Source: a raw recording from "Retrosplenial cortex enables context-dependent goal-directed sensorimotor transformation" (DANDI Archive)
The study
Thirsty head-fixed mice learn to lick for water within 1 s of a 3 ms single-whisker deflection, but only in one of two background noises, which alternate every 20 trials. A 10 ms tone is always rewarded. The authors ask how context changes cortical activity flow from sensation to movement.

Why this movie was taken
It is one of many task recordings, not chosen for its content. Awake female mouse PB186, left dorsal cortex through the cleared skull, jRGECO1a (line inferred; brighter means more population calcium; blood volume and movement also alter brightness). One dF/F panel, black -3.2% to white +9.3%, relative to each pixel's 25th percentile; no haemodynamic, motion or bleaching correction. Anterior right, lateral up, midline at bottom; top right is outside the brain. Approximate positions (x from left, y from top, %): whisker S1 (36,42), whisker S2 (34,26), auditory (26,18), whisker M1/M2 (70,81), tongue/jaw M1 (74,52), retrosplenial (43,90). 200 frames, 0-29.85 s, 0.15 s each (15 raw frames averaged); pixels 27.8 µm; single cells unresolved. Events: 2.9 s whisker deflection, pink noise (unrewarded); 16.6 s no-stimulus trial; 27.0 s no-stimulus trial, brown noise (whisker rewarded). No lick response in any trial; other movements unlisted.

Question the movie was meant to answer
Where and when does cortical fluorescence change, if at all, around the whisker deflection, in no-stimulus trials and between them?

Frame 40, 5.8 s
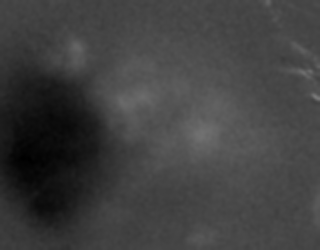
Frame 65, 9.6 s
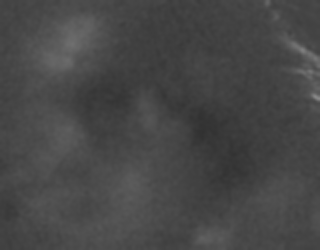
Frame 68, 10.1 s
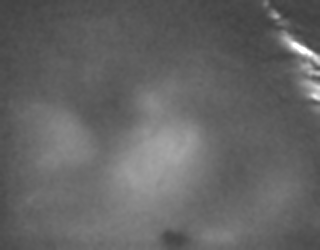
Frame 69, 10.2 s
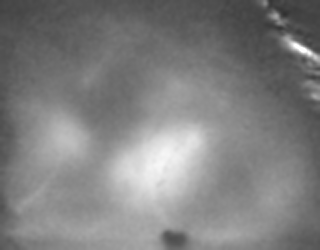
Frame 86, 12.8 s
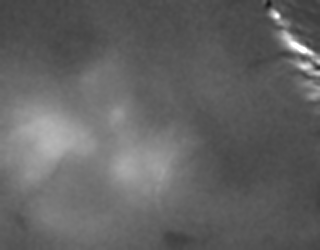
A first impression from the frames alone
Auditory cortex fires alone, perhaps at the noise switch, and a likely movement bout follows. Frames and notes: auditory cortex rises from about 1% at 8.9 s to about 4% at 9.3 s in two foci while visual cortex is suppressed. An orofacial/forelimb focus follows at 9.8 s and the limb maps at 10.1 s. No tone is listed. The background puts pink noise at 2.9 s and brown noise at 27.0 s, so the context changed somewhere between them; its time is not given and my notes overlooked this. Inference: auditory neurons may be responding to the change in noise spectrum, with two fields recruited, and the mouse may then orient or move. If so, this frame series catches the context update itself. A spontaneous event or an unlisted sound remains possible, and weaker auditory foci at 5.8 and 6.8 s favour caution.

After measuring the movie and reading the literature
Hearing cortex flash, probably the background noise switching
In one recording of one mouse, the hearing area of the cortex lit up almost alone for about half a second, most likely because the background noise changed, a response the source paper already reports as an average; a likely movement began about a second later, and no link between the two was tested.

The decisive test, the time of the noise switch, could not be run: no session log or microphone is available here. What follows rests on one event in one movie.

The first reader saw a real event. Between 8.85 and 9.15 s the auditory region of PB186 rises from 0.2% to 3.2%, then decays to 0.5% by 9.9 s. It has two touching peaks separated by a shallow dip. In 4 of 200 frames, and no others, it outshines nearly all the rest of the cortex. Visual cortex is briefly dark, but it is equally dark at other times. A small focus between whisker and tongue/jaw S1 follows at 9.75-9.9 s, and the limb map leaps at 10.05 s, when the off-brain corner begins to flicker, which suggests movement.

Is it auditory activity? The same mouse's response to a tone in rec_16214018 has nearly the same footprint (r about 0.8), and that template picks 9.15 s as its best match here. Averaging, smoothing or percentile subtraction could not make such a transient; blood and motion are unlikely, though uncorrected.

Is it the noise switch? The background is pink at 2.9 s and brown at 27.0 s, so a switch occurred between them. The paper states that context transitions activate auditory cortex within 100 ms, and the caption of Figure 3-figure supplement 5A says it shows this. Only one strong auditory event lies in that interval. Copies of it added at 47 other times, movement periods included, were all detected, and 35 of 35 at half size, so a similar response elsewhere was probably not hidden.

Against this, the same mouse with brown noise listed throughout shows unlisted auditory events at 5.55-5.85 and 7.2 s, and one at 14.7 s with equal contrast (2.29 against 2.03), though broader and more posterior. The retrosplenial rise is within ordinary fluctuation (95th percentile). The 0.15 s bins cannot test a 100 ms latency. None of the 5 other movies contains a switch. I therefore put the switch at about 60%, a spontaneous event at 27% and an unlisted sound at 10%.

Did it lead to the movement? One pairing cannot say. Four other limb onsets had no comparable auditory lead. Sounds do trigger uninstructed movements in mice (PMC13326863, PMC9905016), but the delay of about one second is long beside the fastest.

The central idea, auditory cortex marking the context change, is already in PMC13313688 as an average. What is left is one probable single-trial example and an untested bout. Aligning face and calcium signals to every switch in the session files would settle both. The result is sound but mostly ordinary.

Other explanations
Spontaneous auditory event, about 27%. For: in the same mouse, auditory-dominant activity without a listed stimulus at 5.55-5.85 s (1.4-2.0%), 7.2 s, and a stronger, broader event at 14.7 s (contrast 2.29, about 4%); two unlisted contrasts of 1.77-1.87 in rec_16213985 when the location is searched; focal events are common in other areas. Against: none matches the main event's exclusivity, place and duration together. My first draft called the main event about twice as strong as the isolated ones; the 14.7 s event does not fit that.
Unlisted sound, including rig noise or a sound made by the mouse, about 10%. No microphone or video was available. Against self-made sound: the corner stays still until 9.9-10.05 s, but small face movements would not show there.
Blood or motion artefact, about 3%. Against: rise within 0.3 s, focal shape matching the tone map, no vessel outline, still corner, none in the tdTomato movie (a different mouse). No haemodynamic correction was applied.
Motor preparation, overlapping the above. Against: 4 of 5 earlier-or-later limb onsets before the clip's last second (14.55, 18.6, 19.65, 24.0 s) lack a comparable auditory lead (contrast at most 0.98, against 1.95 before 10.05 s).
Processing: averaging 15 raw frames blurs time, smoothing could merge or soften foci, and percentile subtraction only adds a fixed offset per pixel. None could create a focal transient over several frames. The 30 s excerpt does limit the base rate, and hides what lies before and after.

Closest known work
PMC13313688 (source; opened, selected passages) is the nearest: same dataset and method; auditory activation within 100 ms of the noise switch. Differs: an average, while here it is one event without a timestamp, followed by a probable bout. What is left as new: at most that untested bout.
PMC13326863 (opened, passages): tones trigger whisking and whole-body twitches, and many auditory neurons respond differently around spontaneous and sound-triggered whisking. Differs: tones, cellular imaging.
PMC9905016 (opened, passages): sounds evoke stereotyped uninstructed movements that explain sound-evoked V1 activity; some start within 50 ms. Differs: the bout here starts about 0.9-1 s after auditory onset.
PMC13346651 (opened, passages): a brief auditory context cue excites mainly A1 in its first 30 ms, then frontal areas hold the context. Same: auditory cortex marks a context cue. Differs: brief tones each trial, electrophysiology.

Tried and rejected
Second switch response between 16.6 and 27.0 s: none comparable (contrast at most 0.84, at 23.1 s; tone template 0.39 at 20.85 s). Response masked by movement: rejected for events of at least half this size by the injection test, which used the event's own shape and assumes additivity. Positive control: the tone at 11.3 s is detected (contrast 2.56). Auditory events generally precede bouts: not so. Motion and clipping: rejected. The RSC rise as a sign of context change: only the 95th percentile of ordinary changes, so not used. The 13.7 s gap from 2.9 to 16.6 s is the longest listed gap in the six movies, but movement or licking could lengthen it, so it is not counted. The small foci at 5.4 and 5.85 s are weak (contrast 1.05 and 1.11). Claim that no unlisted auditory event is as strong: withdrawn (14.7 s, rec_16214018).

